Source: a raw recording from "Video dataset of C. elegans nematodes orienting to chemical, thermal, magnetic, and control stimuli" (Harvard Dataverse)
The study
The authors film groups of worms in chemical, thermal, magnetic and control conditions, and track their centroids to compare behavioural strategies between conditions.

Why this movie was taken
It is one of several repeats in which coils apply a 0.65 gauss field; sham-current and cancelled-field assays are its controls. Nominally 20-30 wild-type (N2) day-1 adults are placed together in a droplet at the centre of a 10 cm agar square; they can crawl away only once it is absorbed, at an unrecorded time. Field onset and direction in the image are unknown. There is no fluorescent marker: worms are small bright curves in a single greyscale view of about the central 36 mm (roughly 56 µm/pixel, inferred). 360 frames, 5 s apart, about 30 min (inferred; no timestamps). Worms merge when clumped and may leave or re-enter the view; undulations are not resolved. Background subtraction dims worms that stay put for nearly the whole movie and leaves dark halos around clumps. Fixed streaks or marks are taken to be plate features, reflections or pen marks.

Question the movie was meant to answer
How do worms released together move over time in an Earth-strength magnetic field, and are their paths biased in any direction?

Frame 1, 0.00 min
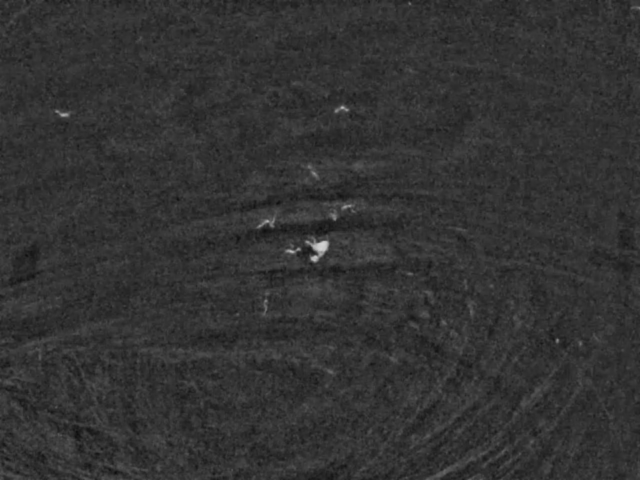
Each animal is a day-1 adult hermaphrodite about 1 mm long, which crawls by passing dorsoventral muscle bends along its body while surface tension presses it to the agar. In other work, worms leaving food make a local search of frequent reversals and turns, then longer runs. They can steer by biasing when they turn or by curving gradually. Earlier work proposed that the AFD sensory neurons allow steering to an Earth-strength field, but this is contested. The assay asks whether such a field biases dispersal that would otherwise spread roughly evenly.

Dispersal has already begun. Many of the worms are probably still in the compact clump, over a millimetre across, where individuals cannot be counted; thin bodies project from its edge. Roughly eight others lie apart, mostly within 5 mm, with one about 8 mm away and another about 16 mm. At typical adult crawling speeds of 0.1–0.2 mm/s, the farthest needed at least one to three minutes, so the droplet had probably released some worms before filming. The clump may be held by leftover liquid film, or its worms may simply be slow to separate.

Most separated worms lie on one side of the clump, but with so few animals and an unknown field direction, this is not evidence of magnetic orientation.

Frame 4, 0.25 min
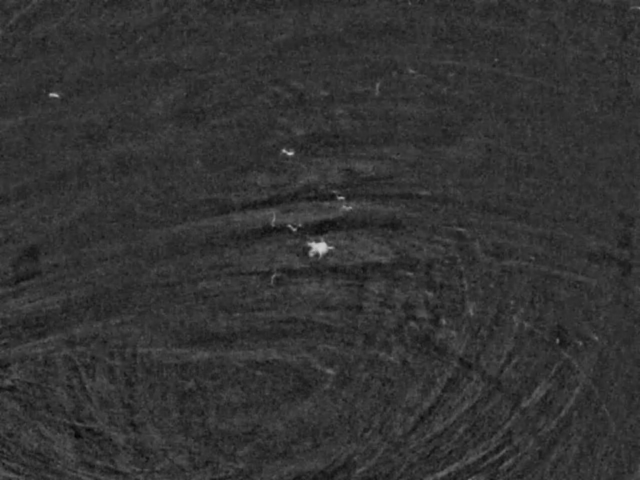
The worms are searching rather than simply dispersing: over 15 s some crawl away from the clump while others go back. Two outlying worms run outward, covering about 2 mm each at roughly 0.12–0.15 mm/s, one curving and speeding up as it goes. The worm nearest the clump crawls back into it. A second heads toward the clump after separating from a neighbour that stays put, and a third approaches from the opposite side by about 1.5 mm. The most distant worm shifts direction back and forth, consistent with a reversal and turn, though head and tail cannot be told apart.

Such mixed movement fits local search, in which frequent turns bring worms back near their starting point by chance. Attraction to residual moisture or other worms' chemical cues is possible but untested. The clumped worms are active, their bodies projecting now from several sides, but none clearly escapes; a leftover liquid film may still hold them by capillary force.

Headings differ between worms, so no shared directional bias is evident.

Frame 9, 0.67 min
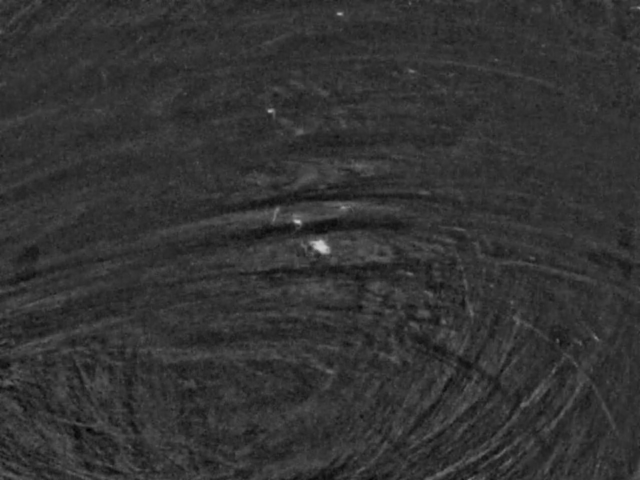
The worms now differ sharply in behaviour: some sustain long runs while others stay put or turn. One outlying worm runs outward about 4–5 mm in 25 s, near 0.2 mm/s, on a gently curving path. A second covers roughly 2.5 mm outward at about half that speed. The most distant worm ends its back-and-forth phase and heads inward about 3 mm, then seems to reorient and is no longer clearly visible.

Nearer the clump, the worm that had been approaching stalls and bends sharply in place without arriving. The worm on the opposite side moves quickly toward the clump and can no longer be separated from it after about 10 s, so it probably joined. Two worms touch and stay together.

The clump itself has drawn in its projecting bodies and become compact. A thin body beside it late on could be the newcomer or a departing worm. Capillary hold or worm contact could explain the cohesion. Inward and outward runs coexist, which shows no shared heading.

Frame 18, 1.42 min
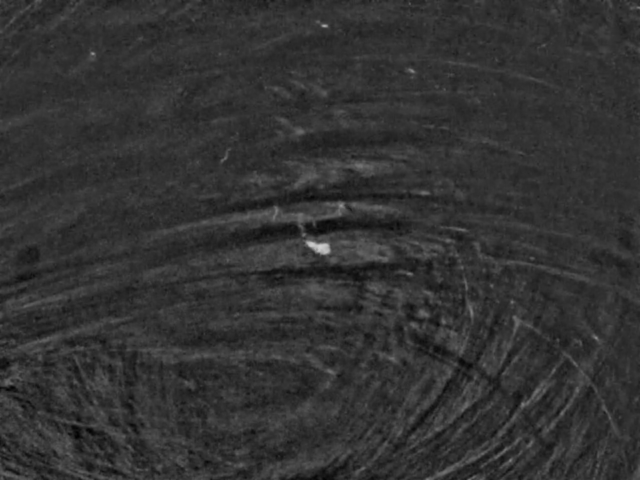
The longer runs now give way to reorientation, as expected of worms whose search mixes runs with turns. The worm about 8 mm from the clump finishes its outward drift by 1.00 min, then swings round and crawls roughly 3–3.5 mm obliquely back in 25 s, near 0.14 mm/s. A more distant worm, probably the one lost earlier, reappears and curves outward about 5 mm in 20 s, then reverses or turns and retraces more slowly. A third meanders within about 1 mm, having ended any run.

Near the clump, the compact form nearest it briefly resolves into two spots, then gives way by 1.17 min to thin bodies strung about 2 mm to the clump's edge. Either worms are rejoining or clumped worms are extending outward; the clump has grown an arm on that side, but no clear escape follows. Two slender worms further out flex with almost no displacement, so they are probably dwelling.

Opposing turns still show no shared heading.

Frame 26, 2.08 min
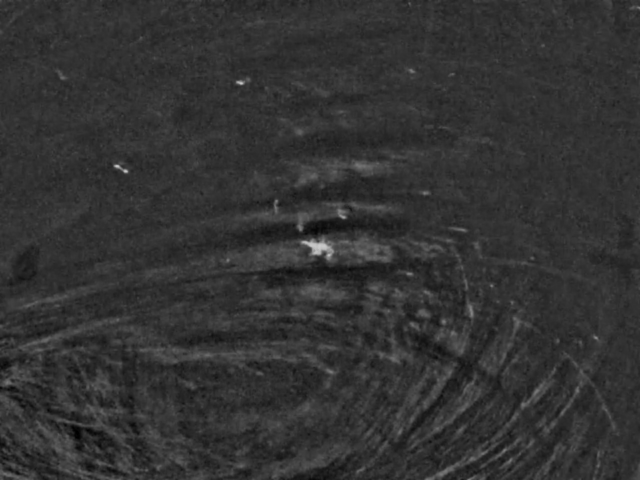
The free worms keep alternating runs with reorientation, while the clump loosens without visibly releasing anyone. The worm that had been crawling obliquely inward does not home: it comes no closer than about 7 mm. Crawling at about 0.2 mm/s, it begins to draw away again, slows to nearly half that over 10 s, then turns sharply and speeds up, ending roughly 12 mm away. A more distant worm runs about 5.5 mm inward in 25 s, bends, backs up by less than a millimetre, then leaves on a new heading. That sequence fits a reversal and turn, in which command interneurons in other work switch the body wave from forward to backward. A third, about 16 mm out, loops about for some 40 s and ends only about 2 mm from where it began.

The clump's earlier arm is drawn in by 1.50 min, so it was not the start of an escape. From about 1.7 min bodies project again, on opposite sides, and a nearby worm briefly bridges to the clump before separating. Probably the worms push outward while leftover film or contact holds them. Two slender neighbours still flex in place.

The three worms' turns give no evidence of a common bearing.

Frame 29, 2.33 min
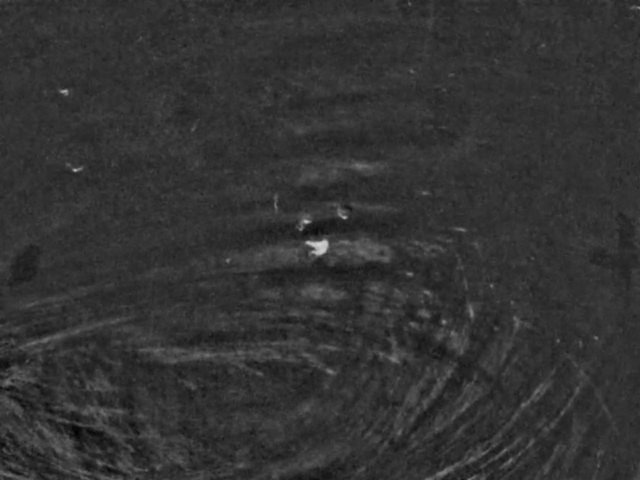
The distant worms are caught in different phases of search: two hold forward runs while a third appears to reverse. The worm that turned sharply last time now keeps running outward, about 2.5 mm in 15 s and fastest at the end, reaching roughly 14 mm from the clump. Another, probably the one that had backed up, runs about 3.6 mm at near 0.24 mm/s. Its path goes mostly across the clump's bearing, so the reorientation did not aim it home. The third, about 17 mm out, advances inward for 10 s, then retreats nearly 1 mm in 5 s, too abruptly for a gradual curve.

Next to the clump, a slender worm curls into a loop and a brighter body appears beside it, either one worm in a deep bend or two touching. The clump withdraws its far-side projections and releases nobody visibly.

The two runners' headings partly overlap, but that is weak evidence of bias, especially since streaks could hide worms on the opposite side.

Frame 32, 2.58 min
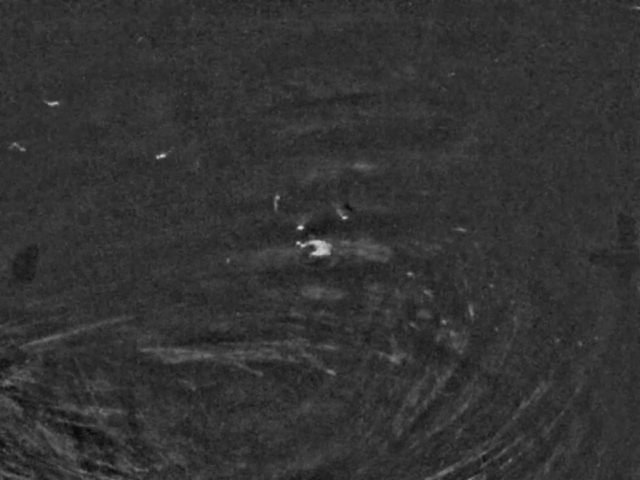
The three distant worms now separate by search phase: one keeps running while the others break off. The worm about 14 mm from the clump holds its course outward, covering about 3.3 mm in 15 s at a steady 0.22 mm/s, and is close to leaving the view. The one that had been crossing the clump's bearing continues at about that speed for 10 s, then slows to roughly a quarter as its body swings round, probably starting a reorientation. The most distant worm goes on retreating for 5 s, veers, then comes back about 1.4 mm, ending within 1 mm of its start. Repeated reversals like these undo net travel.

Beside the clump, the looped form uncoils and a thin body bridges to the clump at 2.50 min. By the end, one compact worm remains apart and the clump has a new arm on that side. Either a neighbour is joining or a clumped worm is reaching out; no escape is clear.

The runs differ by about 60° and the third worm turns back, so no common heading emerges.

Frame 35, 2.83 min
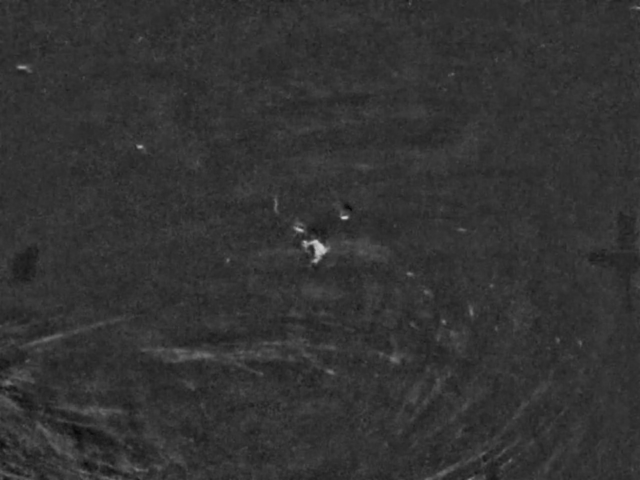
The three distant worms are now all running outward, two of them straight after reorienting. The worm that was close to leaving the view holds its course and is gone by 2.75 min. The next farthest comes inward another 0.8 mm in 5 s, then turns through well over 90° and runs outward about 3 mm in 10 s. At nearly 0.3 mm/s this is a fast forward run, probably begun after a reversal or sharp turn. The worm that had slowed and swung round speeds up gradually, from about 0.05 to 0.13 mm/s.

The clump draws in its arm, then pushes out another on a different side by 2.75 min, so its worms stay active but none visibly escapes. The nearest separate worm unbends from a compact posture without travelling, and the other neighbours flex in place.

The final outward headings lie within roughly 40° of each other. With three worms already on one side of the release point, radial dispersal alone could explain this.

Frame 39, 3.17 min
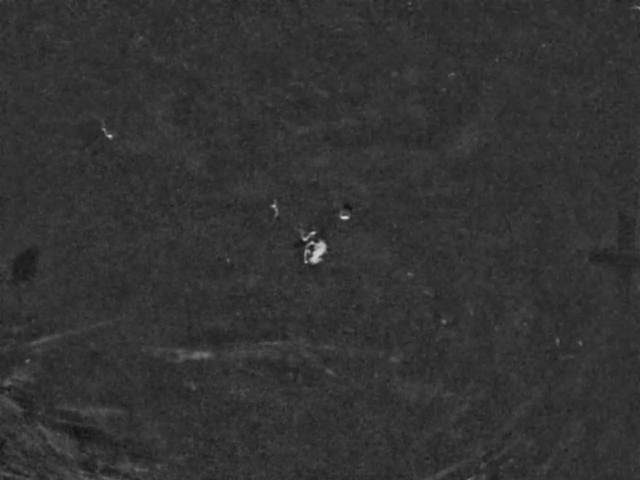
Dispersal now thins the visible group: a second fast runner leaves while the last distant worm keeps to a slower run. The fast worm moves about 1 mm further in 5 s, holding its outward course, and is gone by 3.00 min. The other advances about 2 mm in 20 s, at 0.07–0.09 mm/s and then faster in the last 5 s. The earlier speed-up was therefore not sustained, but its heading persists without a reversal, to about 13.5 mm from the clump.

Beside the clump, the compact neighbour opens into a zigzag longer than one adult by 3.08 min, suggesting two touching worms. A bent body then lies roughly 0.7 mm closer to the clump, without clearly joining. A clumped worm probably forms the arched arm, about one body length, which curls back along the edge rather than leaving. Such bending without escape fits capillary hold or contact, though neither is tested.

Losing outward runners from view limits any measurement of bias.

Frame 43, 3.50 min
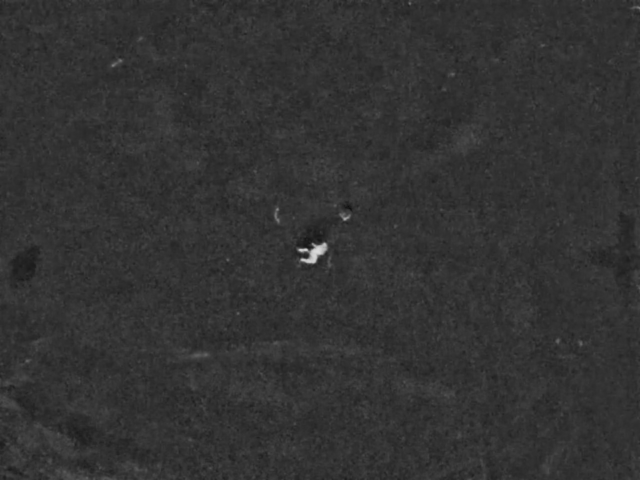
The worms near the clump are more mobile now, but probably trade places with it rather than disperse. The zigzag neighbour resolves at 3.33 min into two separate bodies, supporting the earlier reading of two touching worms. Five seconds later only one thin body remains outside on that side, and by 3.50 min it too is gone while the clump has a new arm there. Both worms probably rejoined, though neither merger is seen directly. The earlier arched arm had already folded back against the clump by 3.25 min.

On the opposite side, a faint body about one adult long now lies roughly 0.7 mm from the clump. It may be an escaping worm, or one of the two neighbours that crawled around.

The last distant worm speeds up to about 0.2 mm/s and bends its path away from the straight outward line, reaching some 15 mm from the clump. This gradual curve needs no reversal, but one path cannot show magnetic steering. The two remaining neighbours mainly change posture in place.

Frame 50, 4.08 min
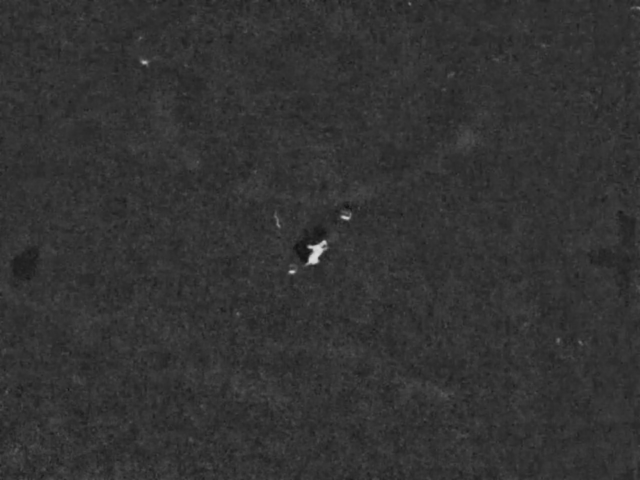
A worm beside the clump now stays free of it but skirts its margin rather than dispersing. The faint body seen last time can probably be followed around the clump to the opposite flank, covering about 2 mm in 25 s at roughly 0.1 mm/s. It then slows and shortens into a compact, probably curled posture by 4.08 min, still within about 1 mm of the edge. A moist boundary or contact cues could keep it close, but local search by turning would look similar.

The last distant worm's run breaks down. Its curve carries it slightly inward at about 0.13 mm/s for 10 s, then it nearly stops, shifting less than 0.5 mm over the next 25 s while its posture changes. It is probably pausing or reorienting about 14.5 mm out.

The clump draws in its arms by 3.67 min, then projects new ones by 4.00 min without a clear release. The other two neighbours still bend in place. The stalled run adds no evidence of a sustained heading.

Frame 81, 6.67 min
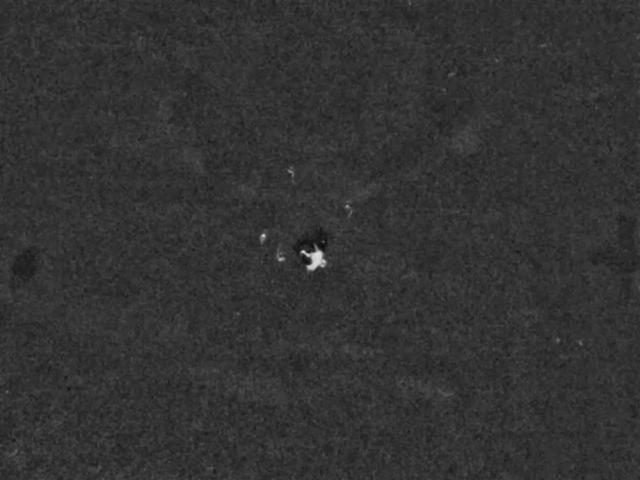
The far worm's long pause proves to be a reorientation, after which it comes most of the way back. It shifts about 1.7 mm by 4.50 min, then runs across and inward at a net 0.10–0.17 mm/s until 5.83 min. It next loses about 1 mm, probably through a reversal, and resumes inward. Having been some 14.5 mm away, it ends about 5 mm from the clump. Random turning could produce this, as could attraction to moisture or worm cues; its last leg does not point straight at the clump.

The worm at the clump's margin stays within about 2 mm, moving along that flank and back. One slender neighbour shifts only about 1 mm, while the other keeps flexing in place. The clump loosens around 5.33 min, with several bodies extending, but none is clearly released, so film or contact may still hold its members.

The far worm's return nearly opposes its earlier outward course, which weakens the case for a fixed magnetic heading.

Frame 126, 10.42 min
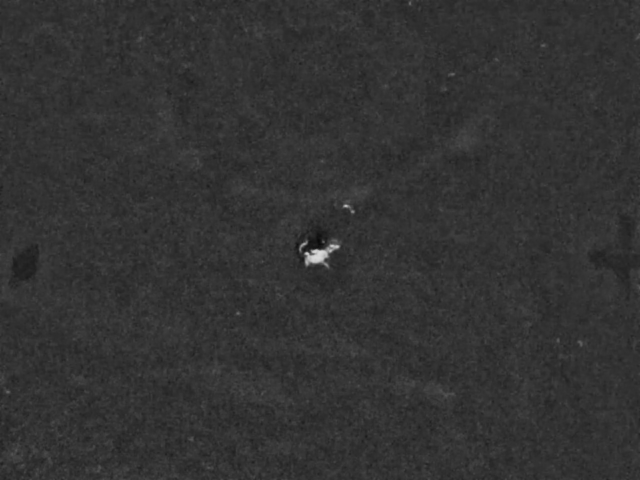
The worms keep exchanging between the clump and the nearby agar, and almost all the loose group joins the clump. The returning worm pauses about 4 mm out, then crawls past one flank within 2 mm of the clump's centre at about 7.6 min. It continues to roughly 3 mm on the far side, so it was not simply homing. As it passes, a body on the clump's edge comes free by 7.75 min, the first clear release, and reaches about 3.5 mm by 8.00 min.

One slender neighbour, free from the start, crawls in and merges by 8.25 min. The released worm then turns back and merges by 8.75 min. The worm that had passed by lingers, and probably joins at about 9.1 min. Three worms thus arrive from different sides within a minute, which turning near the start point could produce, as could an attractive cue or wet agar.

A distant worm enters the view at 8.58 min, dithers 15–17 mm out and leaves by about 10 min. The last neighbour settles into one bent posture.

By 10.42 min a curved body is detaching from the clump while others project. Such traffic argues against a film holding every member. No shared heading emerges.

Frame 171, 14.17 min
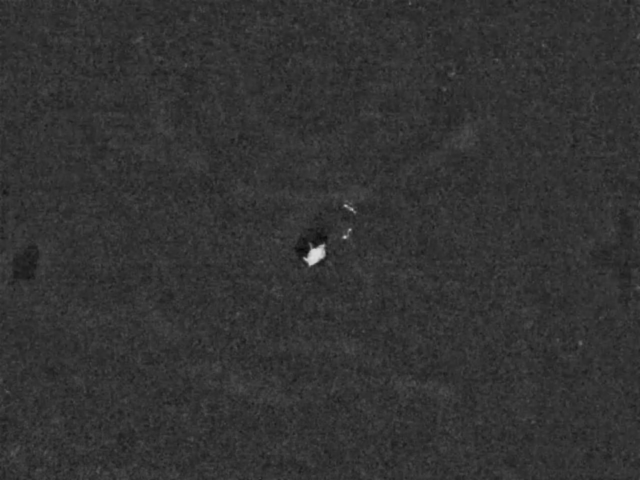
A worm completes one short excursion, then the clump tightens and lets another out. The curved body at the clump's edge is free by about 10.6 min and creeps round the margin to within about 1.4 mm of the lone neighbour. It doubles back at 11.00 min and merges by 11.25 min. It left and came back within a minute without being pulled in from contact, so film cannot explain the whole trip; a turn close to the start, as in local search, could.

Arms project until about 13.2 min, then the clump draws them in. A second worm emerges at its edge at 13.67 min and lies S-bent about 1.3 mm away by 14.17 min.

In other work, the N2 form of the neuropeptide receptor NPR-1 makes worms feed alone on food (PMC6224195), so aggregation of that kind is not the obvious explanation. Indole ascarosides can nevertheless attract hermaphrodites (PMC3254649), so chemical cues remain possible, as do residual moisture, contact or sluggish worms.

The lone neighbour holds nearly the same bent posture, shifting it only slightly and slowly. It may be injured, stuck or quiescent rather than merely dwelling. With no long runs evident, this interval cannot test magnetic bias.

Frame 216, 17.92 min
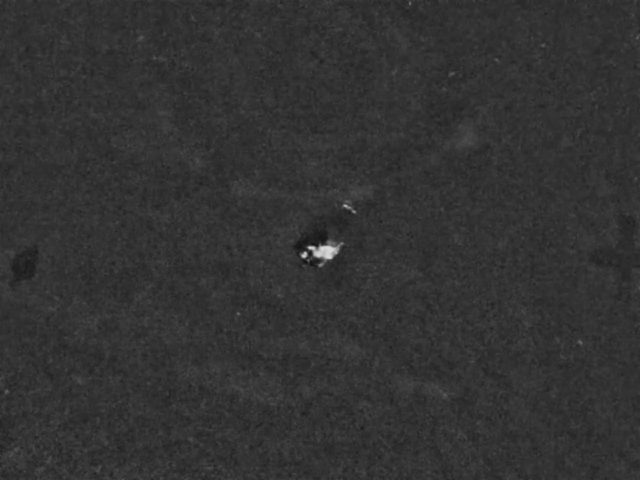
The worms make short excursions from the clump and rejoin it, while the clump itself spreads. The S-bent worm is back in by 14.33 min. Another leaves at 15.33 min, crawls out to about 3.9 mm by 16.08 min and pauses. It then curves back at up to 0.2 mm/s and merges on a different side at about 16.7 min. A second stretches from the edge, comes free by 16.50 min, wanders along that flank and rejoins by 17.33 min. A third pops out at 16.92 min and returns by about 17.3 min. Each loop lasts from under half a minute to about a minute and a half. All end at the clump although they start on different sides, which suggests that something keeps turning worms back. Frequent turns alone, moisture or chemical cues could do so.

By 17.92 min the clump has lengthened to about 2.5 mm, with gaps between bodies, so its worms remain mobile. Weakening film or more crawling could explain this.

The lone neighbour keeps almost the same posture throughout, which strengthens the case for injury, sticking or quiescence. Excursions on opposite sides followed by returns show no sustained magnetic heading.

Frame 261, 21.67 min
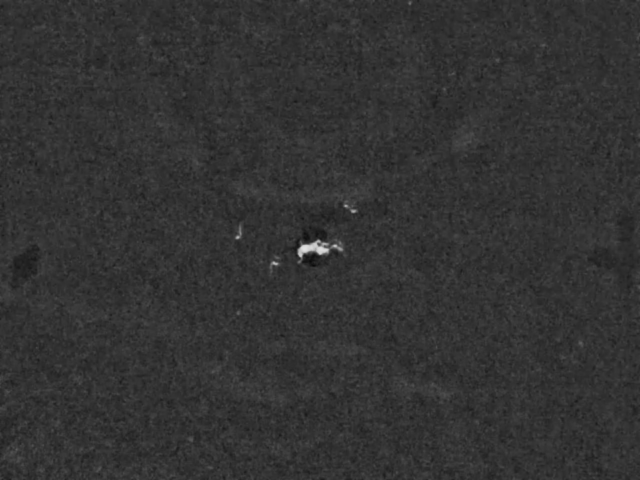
Two worms now make their excursions last, roaming near the clump instead of quickly rejoining. The first comes free on one flank by about 18.6 min. It circles past the clump to within about 1.1 mm of the lone neighbour at 19.58 min, then doubles back and runs out to about 5.5 mm. It loops inward, runs out again to about 7 mm at 21.2 min, then curves back to about 4.3 mm by 21.67 min. From 18.83 min it crawls some 27 mm at about 0.16 mm/s, yet ends that near: brisk crawling combined with repeated turning buys little net spread. Another worm freed at the same time merely skirts the margin and is back by about 19.4 min.

The second roamer leaves the clump's opposite end by about 19.9 min and curves around it, mostly at 2–2.5 mm, without turning away. Such turn-backs fit local search, though a moisture or chemical gradient could also keep worms near.

The clump contracts to about 1.3 mm at 21.00 min, then stretches to about 2.5 mm, so its members still move against whatever holds them. The lone neighbour changes posture slightly at about 18.1 min but stays in place.

Both roamers end on the same side, but by a return and an arc, so this is poor evidence of magnetic heading.

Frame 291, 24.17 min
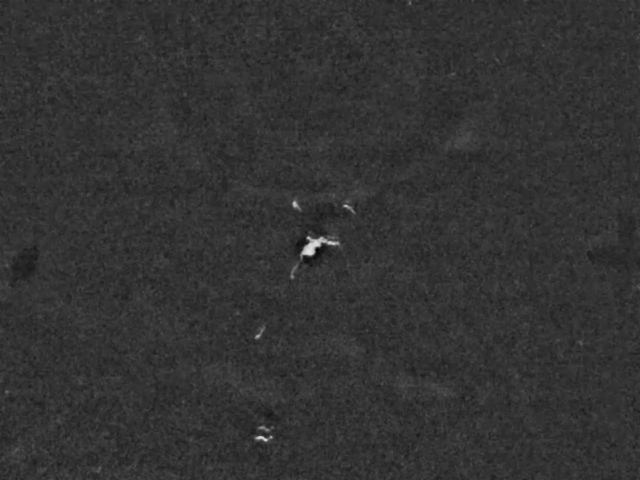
The roaming worms rejoin the clump, and others now turn excursions into long runs. One roamer merges by about 21.8 min and the other by 22.33 min; three further worms lie free on the opposite flank by 22.50 min.

One of these, released at about 22.4 min, skirts the clump and from 23.00 min makes a sustained curving run at about 0.19 mm/s, ending about 11 mm out. Another climbs to within about 1 mm of the lone neighbour at about 23.0 min, turns back, probably skirts the clump and runs to about 5.5 mm in much the same direction. The third returns to the clump by about 22.8 min. On the other side a new worm frees itself and lies about 2.5 mm out. Parallel faint copies of some bodies keep a constant offset and are probably reflections, so each counts as one worm.

The clump compacts by 23.75 min, then extends long arms, so its members remain mobile. The lone neighbour shifts posture at about 23 min, while the visitor is close, but does not travel; other shifts came without visitors, so this may be chance.

Both outward worms lie on one side, but their last net headings differ by over 80°, so proximity of bearings is weak evidence of magnetic orientation.

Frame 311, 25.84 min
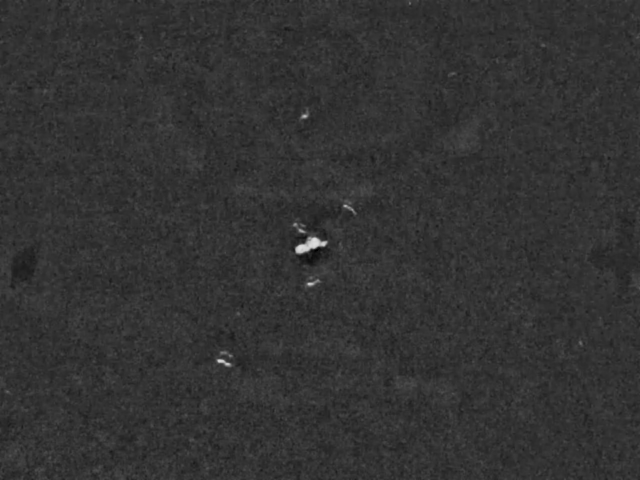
The farthest runner comes back and others set out, as expected when outward runs alternate with large turns. The worm 11 mm out swings round and crawls obliquely inward at 0.14–0.24 mm/s. It slows around 25.00–25.25 min, turns, then runs at about 0.2 mm/s to about 2 mm from the clump's centre. The other outlying worm dithers near 6 mm, then drifts out to about 8 mm.

Individual worms do get free. One crosses beside the clump's arm at about 24.4 min, where two worms could have traded places, then travels nearly 4 mm out, stalls and wanders to about 4.6 mm. From 25.25 min it heads straight back and merges by 25.58 min. Another, freed from the opposite flank at about 24.3 min, meanders past the lone neighbour, then runs outward to about 7.5 mm at 0.12–0.24 mm/s.

The clump draws in its arms as a new body lies just outside it, so film cannot be holding every worm. A return to the clump after a minute on open agar instead points to turning near the start or to some attractive cue, though neither is tested. Outward and returning courses on opposite sides show no shared magnetic heading.

